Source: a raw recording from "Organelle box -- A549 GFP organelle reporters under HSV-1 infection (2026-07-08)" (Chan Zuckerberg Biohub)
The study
Live A549 human lung adenocarcinoma cells, each well carrying one GFP-tagged organelle marker (SEC61B, TOMM20, TOMM70, PEX3 or ATP1B3), were left uninfected or given mCherry-tagged herpes simplex virus 1 (HSV-1) at MOI 3 and imaged every 3 h on a spinning-disk confocal.

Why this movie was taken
It is one field of many in a collection recording organelles, cell shape, nuclei and viral signal together, with and without virus; it was not chosen for what it shows. This is well B4, virus added. Top left: GFP-PEX3, a peroxisome marker (maximum projection, which may not span the full cell depth). Top right: label-free phase, one plane. Bottom left: the virus's mCherry, which fills infected cells, one plane. Bottom right: Hoechst (DNA), one plane. Seven frames, at 0, 3, 6, 9, 12, 15 and 18 h after virus addition; 0.351 µm per pixel. Fluorescence is shown with gamma 0.7 and fixed contrast; the brightest parts can saturate. Bleaching, drift and focus are uncorrected. Cells can move, divide or detach unseen between frames. Uninfected fields (wells A4, D4) are the comparison.

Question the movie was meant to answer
Over 18 h after virus addition, do the peroxisome signal, cell shape, nuclei and viral mCherry change, and if so when and in which cells?

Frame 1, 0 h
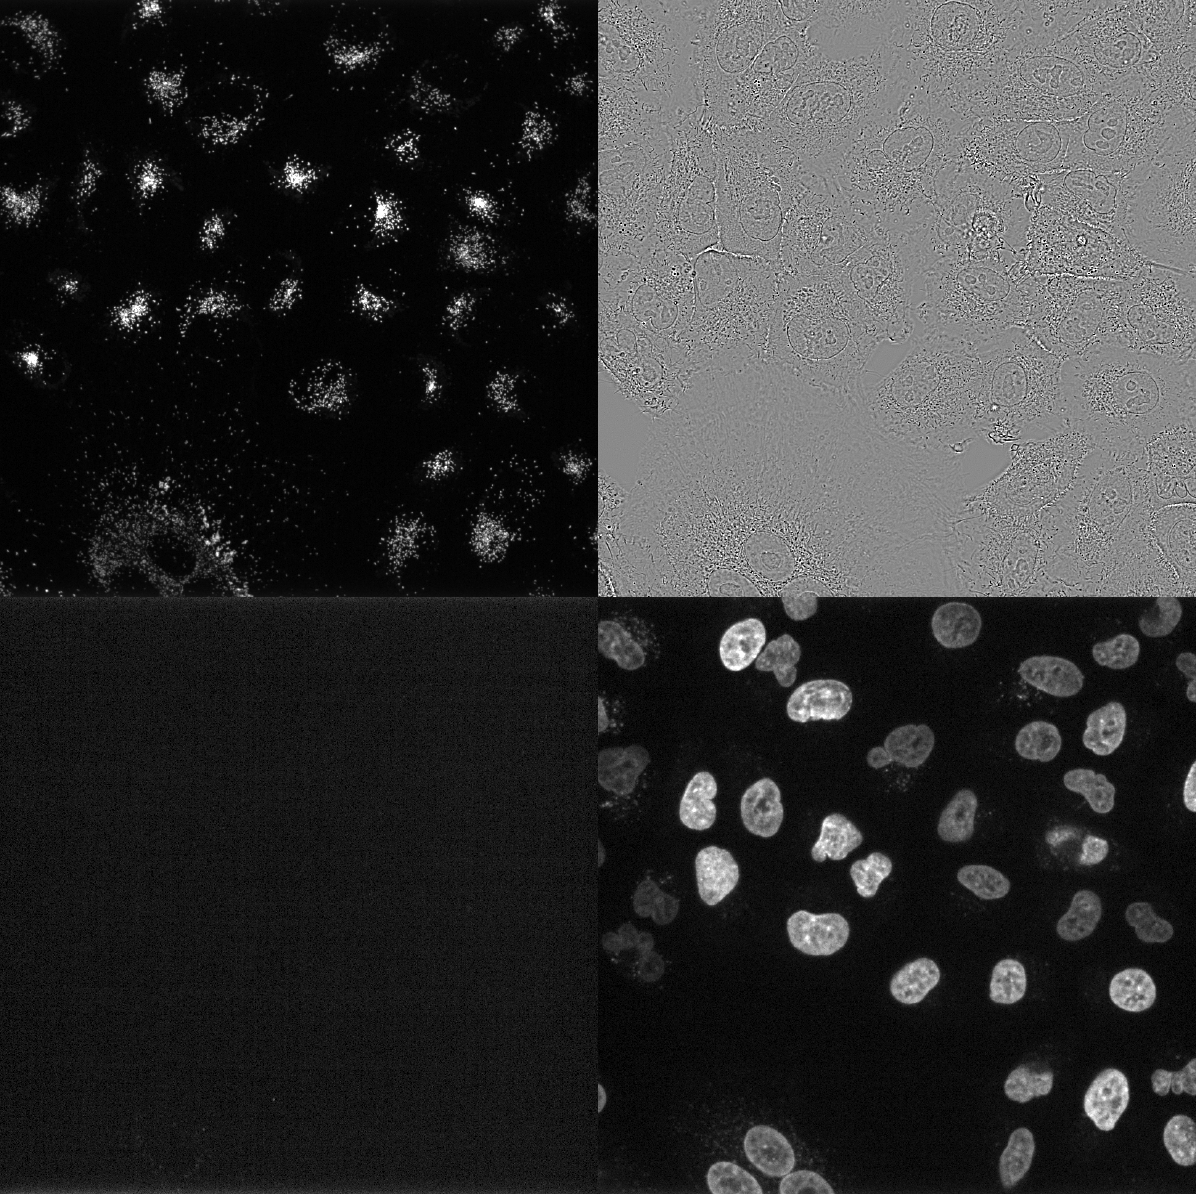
This is a sheet of A549 lung epithelial cells at the moment HSV-1 is added, and nothing yet marks any cell as infected: mCherry is at background, apart from faint granules beside the giant cell's nuclei that are too early to be reporter and are probably autofluorescence. That is expected, since incoming virions must fuse with the cell, ride microtubules to the nucleus and deliver their DNA before viral genes, and the reporter, are expressed.

GFP-PEX3 sits in the peroxisome membrane, where it helps insert other membrane proteins. Peroxisomes oxidise very-long-chain fatty acids, handle peroxide, begin plasmalogen synthesis and carry some antiviral MAVS. In other work, HSV-1 increased peroxisome biogenesis (PMC9366835), probably to supply lipid for its envelope, so the movie can ask whether these organelles multiply, move or disperse.

At baseline, most cells hold their peroxisomes as separate puncta gathered beside the nucleus, probably around the microtubule-organising centre. One giant, very spread cell scatters them far into its cytoplasm; the three nuclei close together there suggest it may be multinucleate. The cells lie flat and mostly touching, with a few gaps. Their nuclei have textured chromatin and dark nucleolar voids, matched by nucleoli in phase. Several are lobed or carry small satellite bodies, irregularities that precede any viral effect and probably reflect this aneuploid tumour line.

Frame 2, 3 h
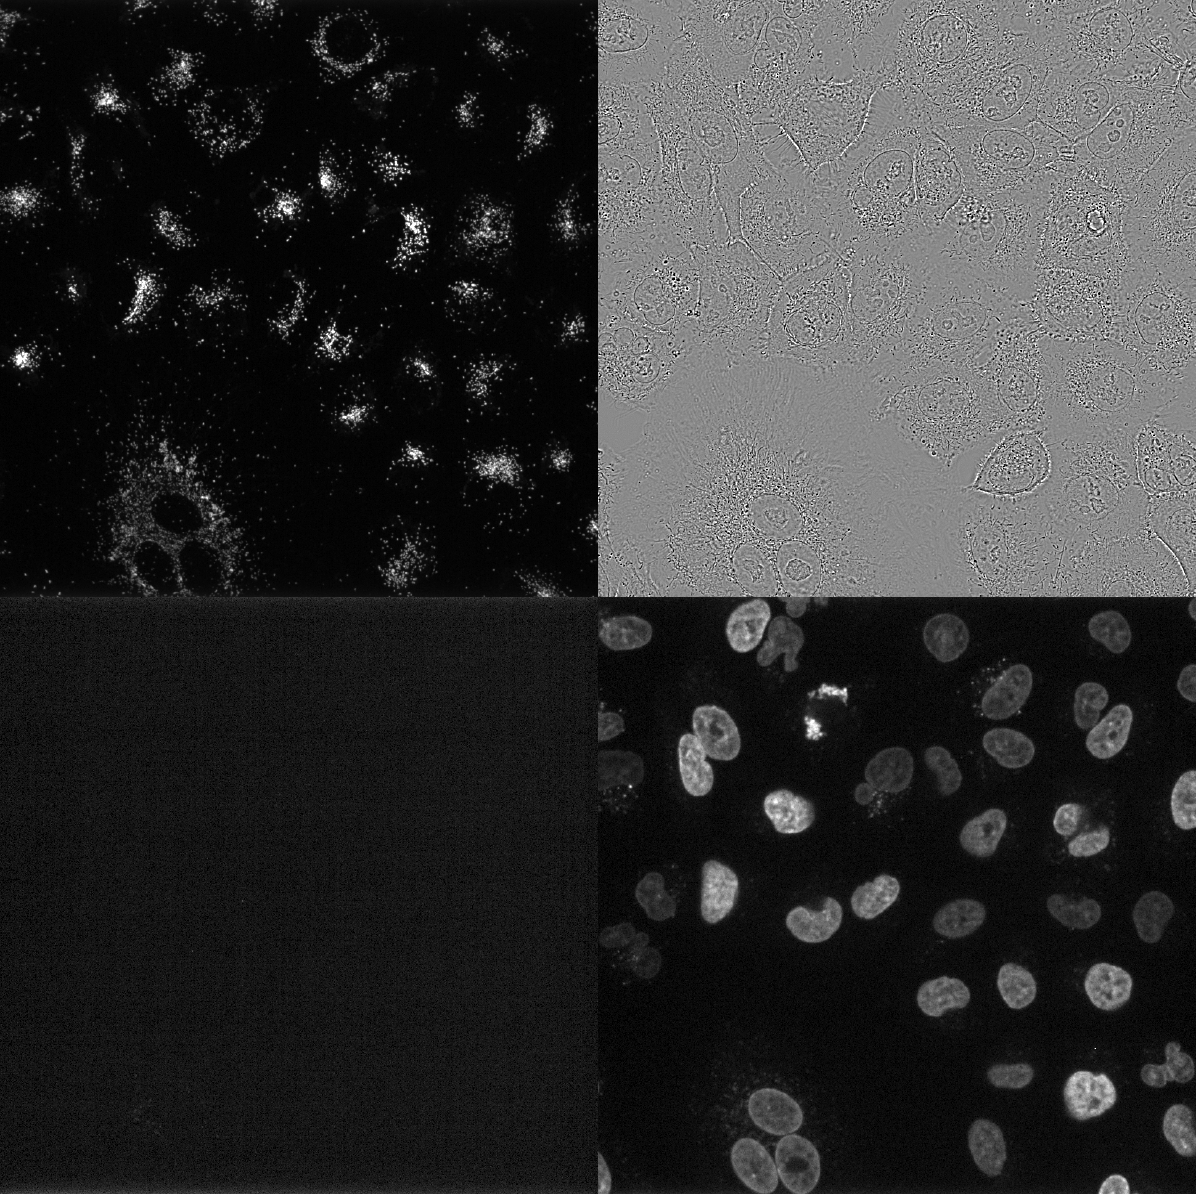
The sheet is still behaving like an ordinary growing culture at 3 h. No cell shows mCherry above background, although infection may have begun: in other work HSV-1 immediate-early genes switch on within this window, before a reporter accumulates.

One cell is probably in mitosis. Its nucleus, intact and coarsely textured at 0 h, has become two very bright, condensed chromatin masses, while its peroxisomes are strewn through the cell, as expected once interphase microtubules give way to a spindle. The masses are unequal and not parallel, so this may be an abnormal division or an oblique slice of a normal one. Chromatin collapse from cell death is less likely, since the cell has not blebbed.

Elsewhere cells shift and one beside the gap has contracted, but peroxisomes remain juxtanuclear. In one cell they sit in the notch of a kidney-shaped nucleus, a typical centrosome site, supporting microtubule anchoring. In the giant cell, one peroxisome field surrounds all three nuclei, strengthening the multinucleate reading.

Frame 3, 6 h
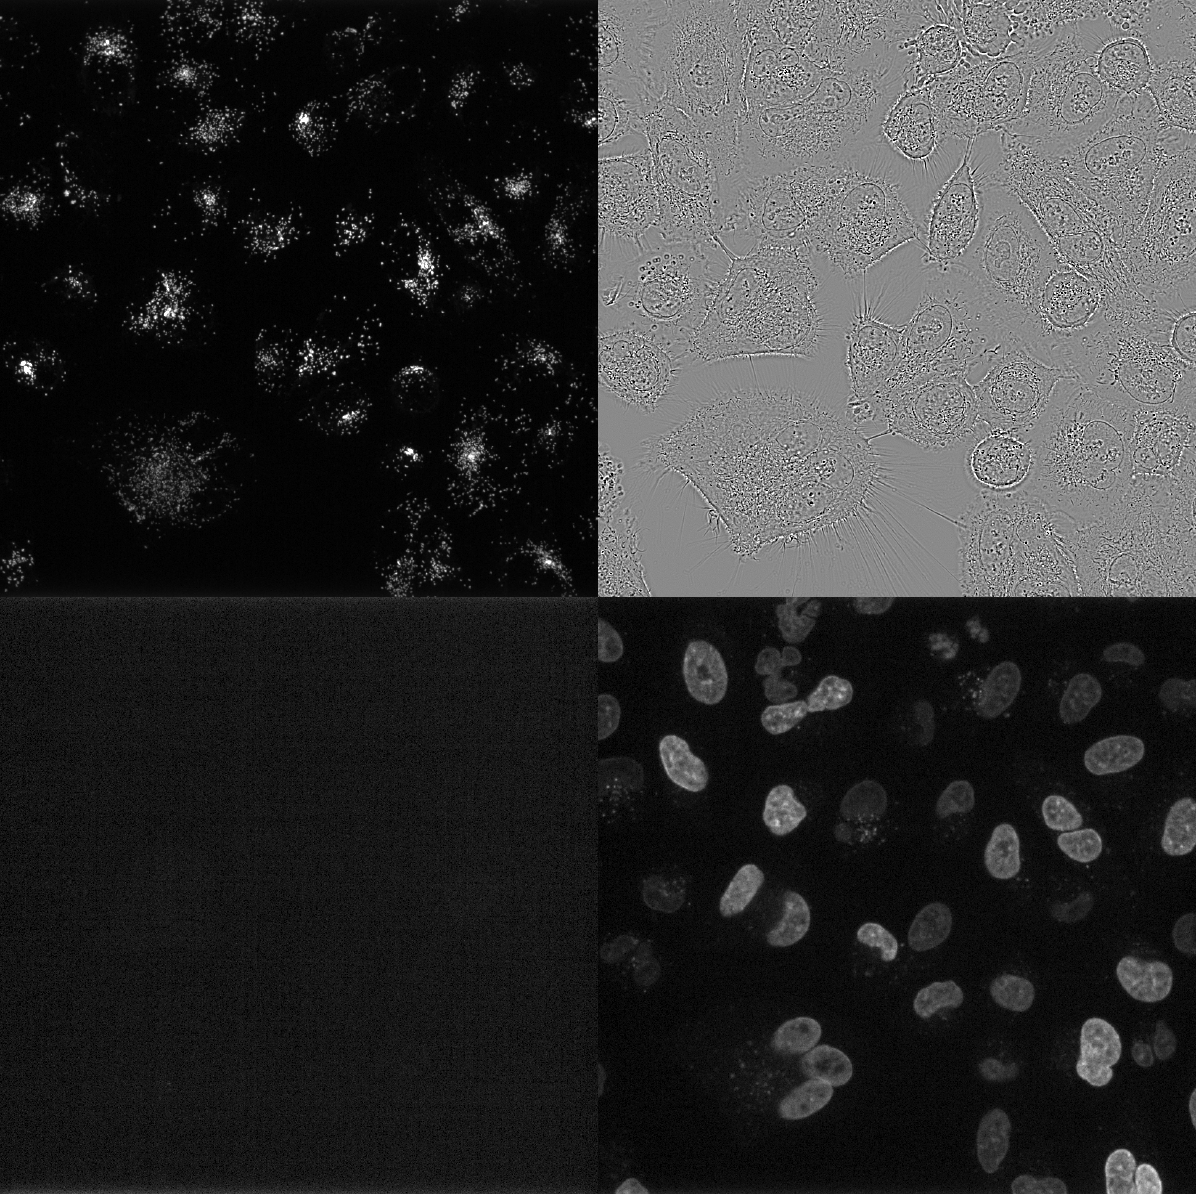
The cells are pulling in and letting go of one another just as the first viral reporter reaches the limit of detection. Two cells, perhaps three, carry diffuse mCherry barely above background: one lies just above the giant cell and keeps a spread shape, and the other two have rounded up. Several further cells have rounded, gaps have opened, and the giant cell has shrunk back, leaving long retraction fibres where its edge was attached. Mitotic rounding or motility could explain single cells, but uninfected fields imaged the same way stay flat and gain cover over this interval, so early HSV-1 cytopathic effect is the likelier cause, acting before most cells show reporter.

The 3 h mitosis probably finished: two similar interphase nuclei now lie side by side there with peroxisomes clustered near them, making an abnormal division less likely. Another cell, with a round nucleus at 3 h, now has two small clumped chromatin masses beneath rounded cell outlines, probably another division, though death is possible.

The giant cell's three nuclei moved together to one side of its peroxisome field, so they share one cytoplasm. Peroxisomes show no clear multiplication. Nuclei in rounded cells look dim probably because they left the focal plane.

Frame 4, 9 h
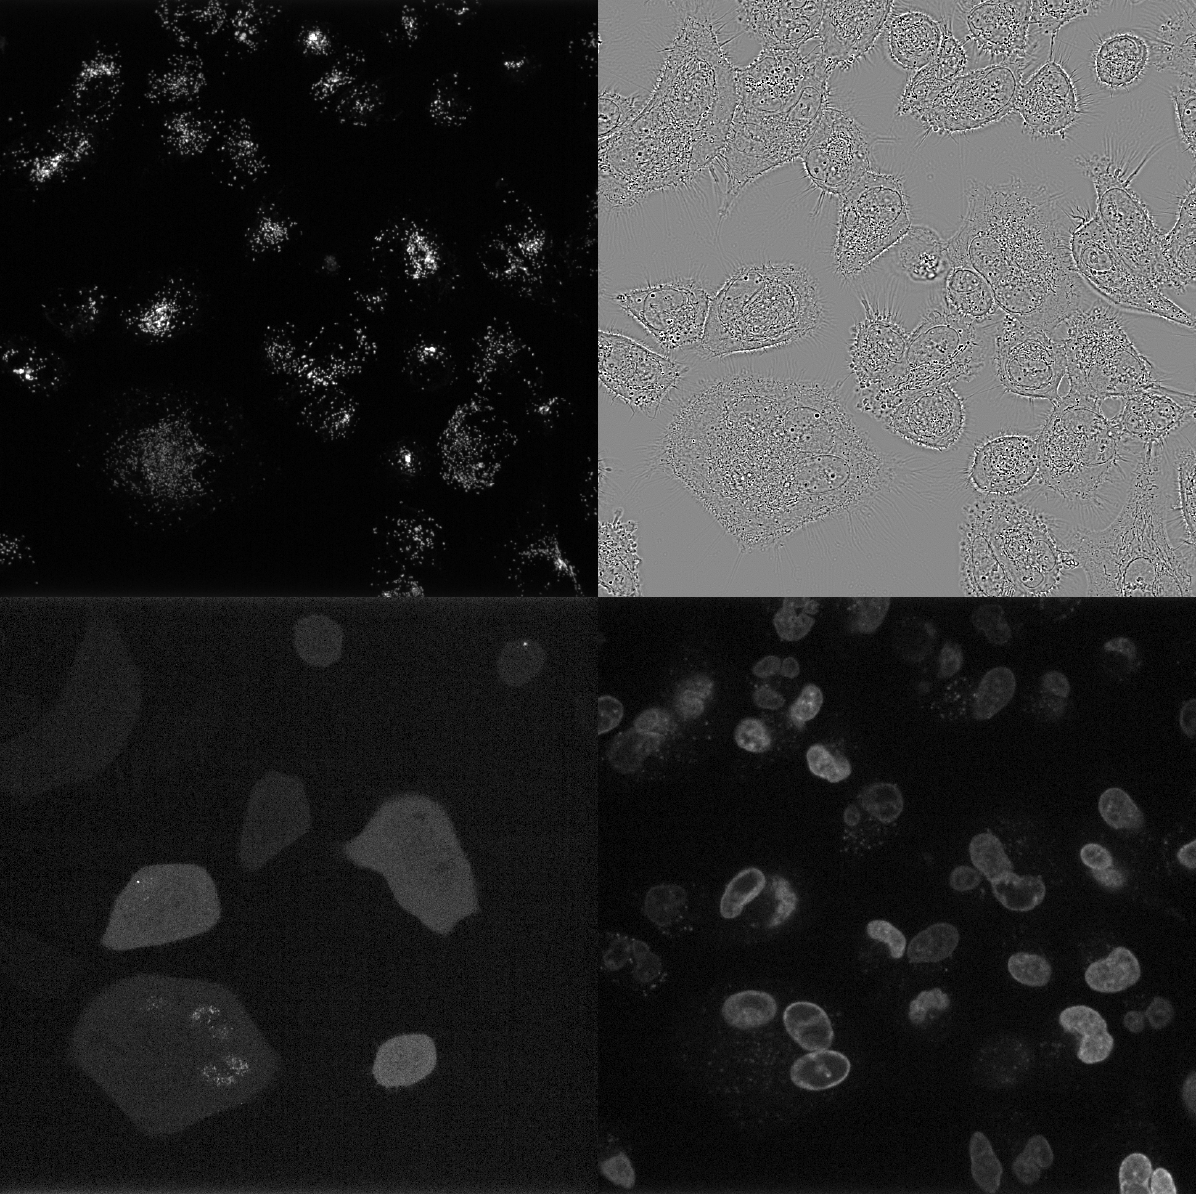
HSV-1 gene expression is now plain: about eight cells carry mCherry, including those barely detectable at 6 h. Levels differ from cell to cell, probably reflecting differences in entry time and genomes received; in other work onset varied between cells by more than 3 h even in one inoculation (PMC5671993).

The giant cell's nuclei show the clearest remodelling. In at least two, chromatin forms a bright rim around a darker interior, while mCherry puncta fill patches within all three. Other positive cells also have rimmed nuclei. In other work, expanding viral replication compartments push host chromatin to the envelope (PMC6832731), which fits here. The puncta may be reporter gathered at replication or assembly sites, but the tag is not specified.

Two cells already rounded at 6 h remain round and are now positive, favouring infection over mitosis for them. Gaps have widened: cells cover about two-thirds of the field, down from about 80% at 6 h, while uninfected sheets keep filling in. Many retracted cells are still mCherry-negative, so they are probably infected below detection or responding to infected neighbours. Peroxisomes stay clustered in most positive cells and in a broad central field in the giant cell, with no clear multiplication; one mCherry-negative cell has dispersed them.

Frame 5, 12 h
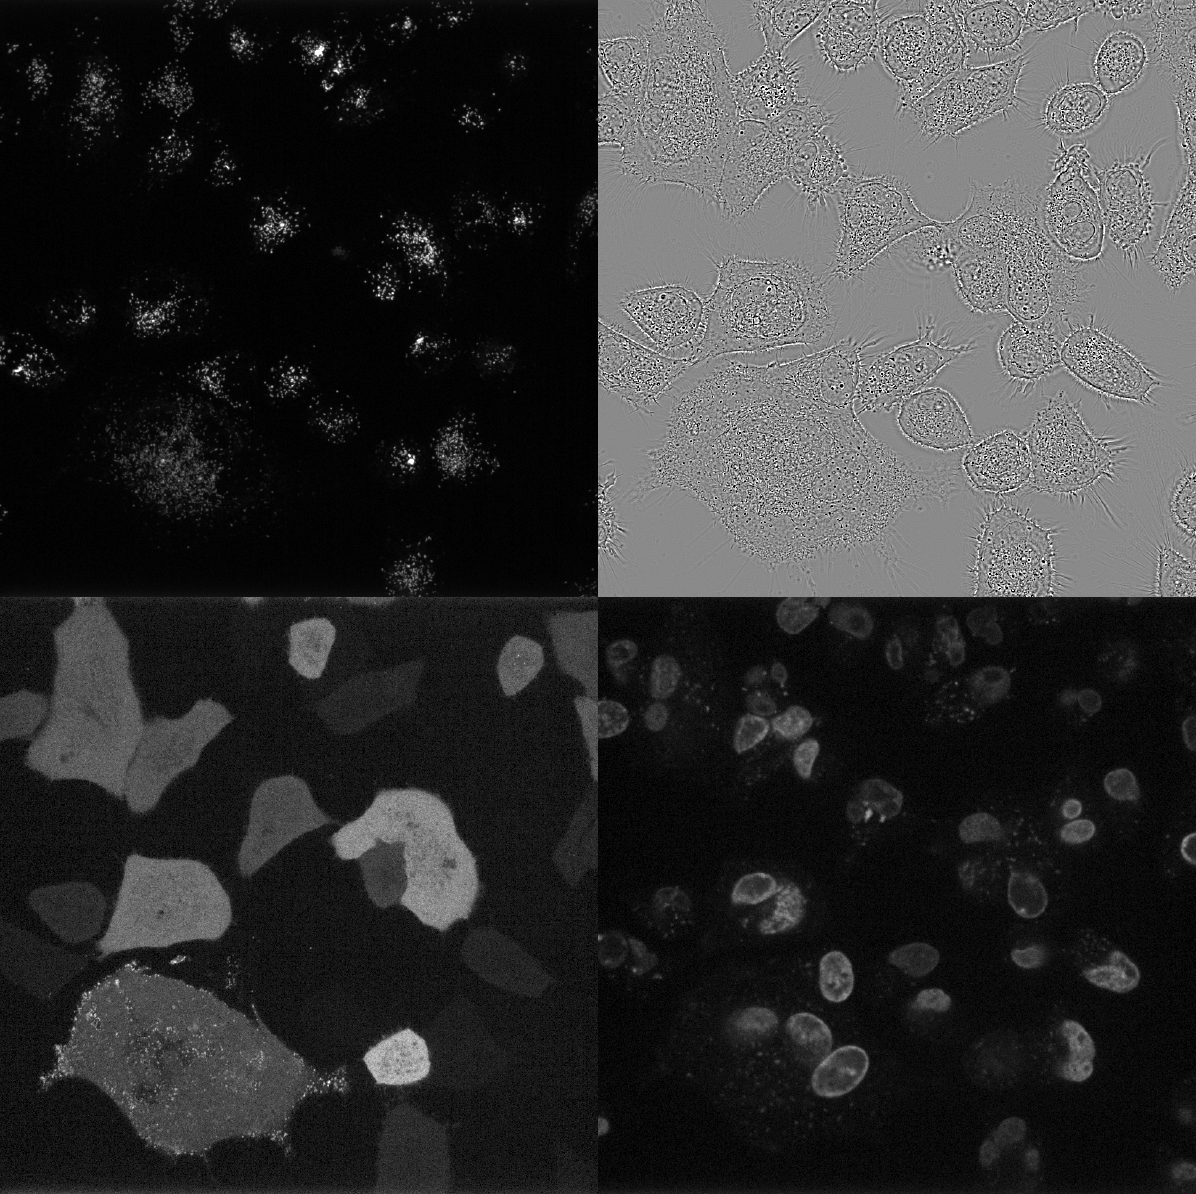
Infection has spread through gene expression to more than half of the sheet, and the giant cell appears to be exporting virus. Cells positive at 9 h are brighter, and at least a dozen more now show mCherry, many only faintly; about two-thirds of nuclei lie in positive cells, against under a third at 9 h. This stagger probably reflects late onset among cells infected by the original inoculum, though second-round infection cannot be excluded.

In the giant cell, mCherry puncta have multiplied about ninefold and now fill the cytoplasm and crowd its edges, while a fainter patch still overlies one nucleus and the other two have blurred out of focus. That suggests assembly in the nuclei continuing alongside egress, and favours capsid- or virion-associated reporter over replication sites alone, although 3 h sampling cannot track particles. A neighbour with almost no diffuse mCherry already has puncta over its nucleus, as the giant cell did at 9 h, so it may be starting its own assembly; virus lying on it is the alternative.

The giant cell's chromatin rims persist. It has spread slightly and other bright cells remain flat, so expression does not force immediate rounding. Field-wide GFP-PEX3 has fallen to about half its 0 h level while uninfected fields hold or gain, so bleaching alone is unlikely; reduced host protein synthesis, or thicker cells leaving the imaged depth, could cause it. Peroxisomes do not clearly multiply.

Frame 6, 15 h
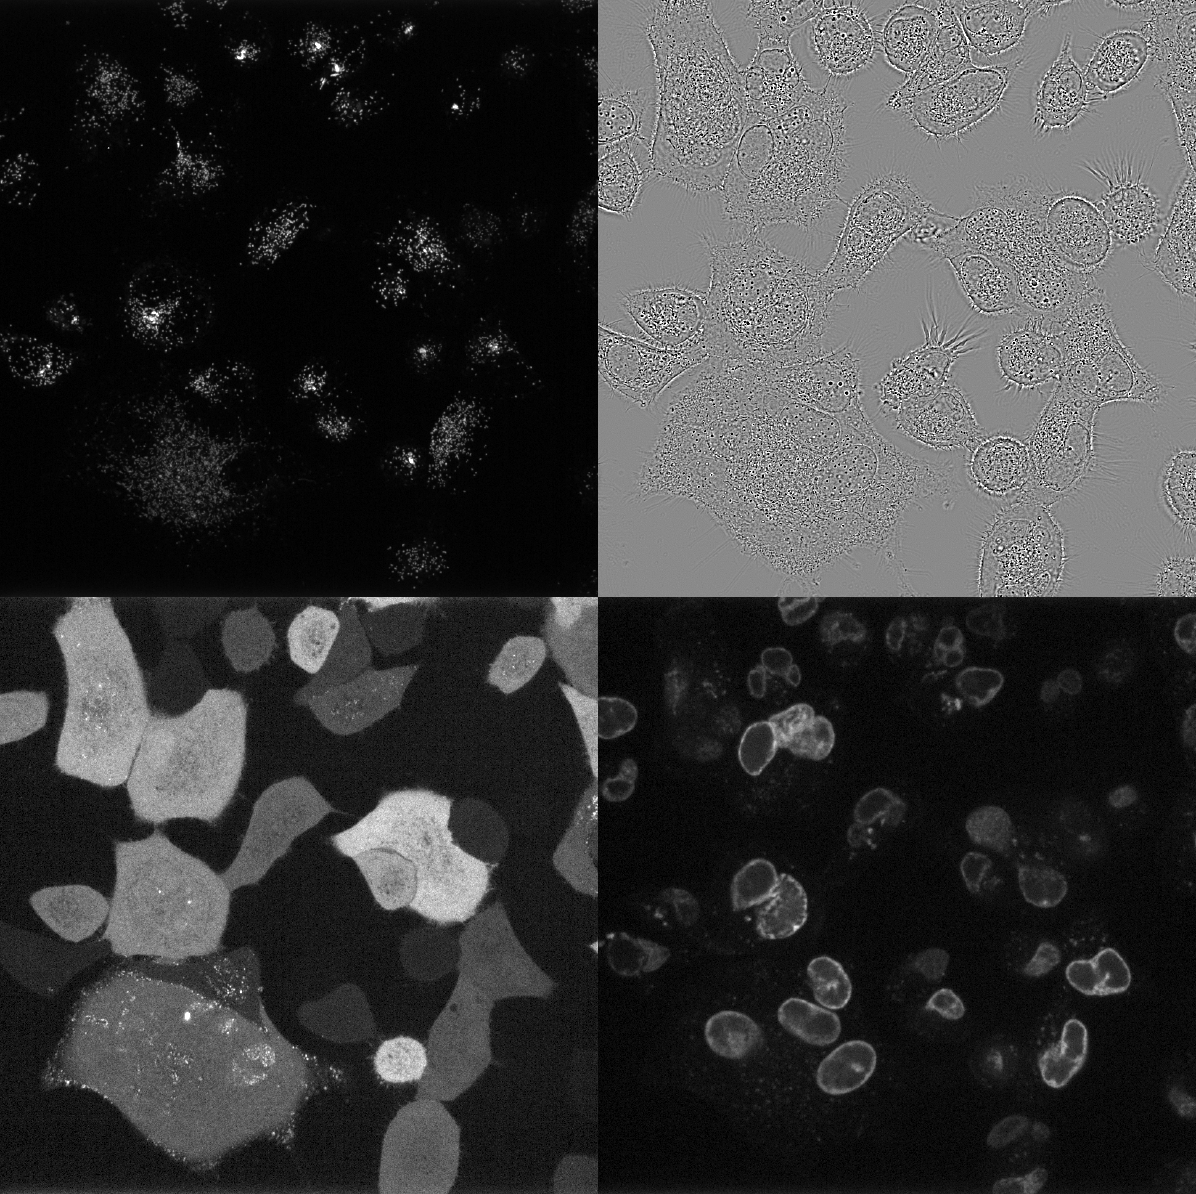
Infection is moving into its late phase across the sheet. Cells faint at 12 h have brightened, nearly all cells now carry at least faint mCherry, and more nuclei show chromatin pushed into a rim around a darker interior, probably by growing replication compartments. Nuclei in the uninfected fields keep their even texture, which ties the rims to the virus.

mCherry puncta appear in more cells, but not in all the brightest, so diffuse reporter level does not predict them. In the giant cell, bright patches overlie at least two nuclei while puncta remain at its edge, so assembly is probably continuing alongside export, although focus affects which nuclei show patches. Its neighbour, which had puncta over its nucleus but almost no diffuse mCherry at 12 h, now has faint diffuse signal, more puncta and a rimmed nucleus. Puncta therefore came before diffuse reporter there, probably a late onset from the inoculum, though spread from the giant cell is possible.

The brightest small cell, round since 6 h, has contracted further, from about 340 to 250 µm² in this plane, while other positive cells stay spread or have enlarged. Peroxisomes remain clustered in most cells and broad in the giant cell, without clear multiplication.

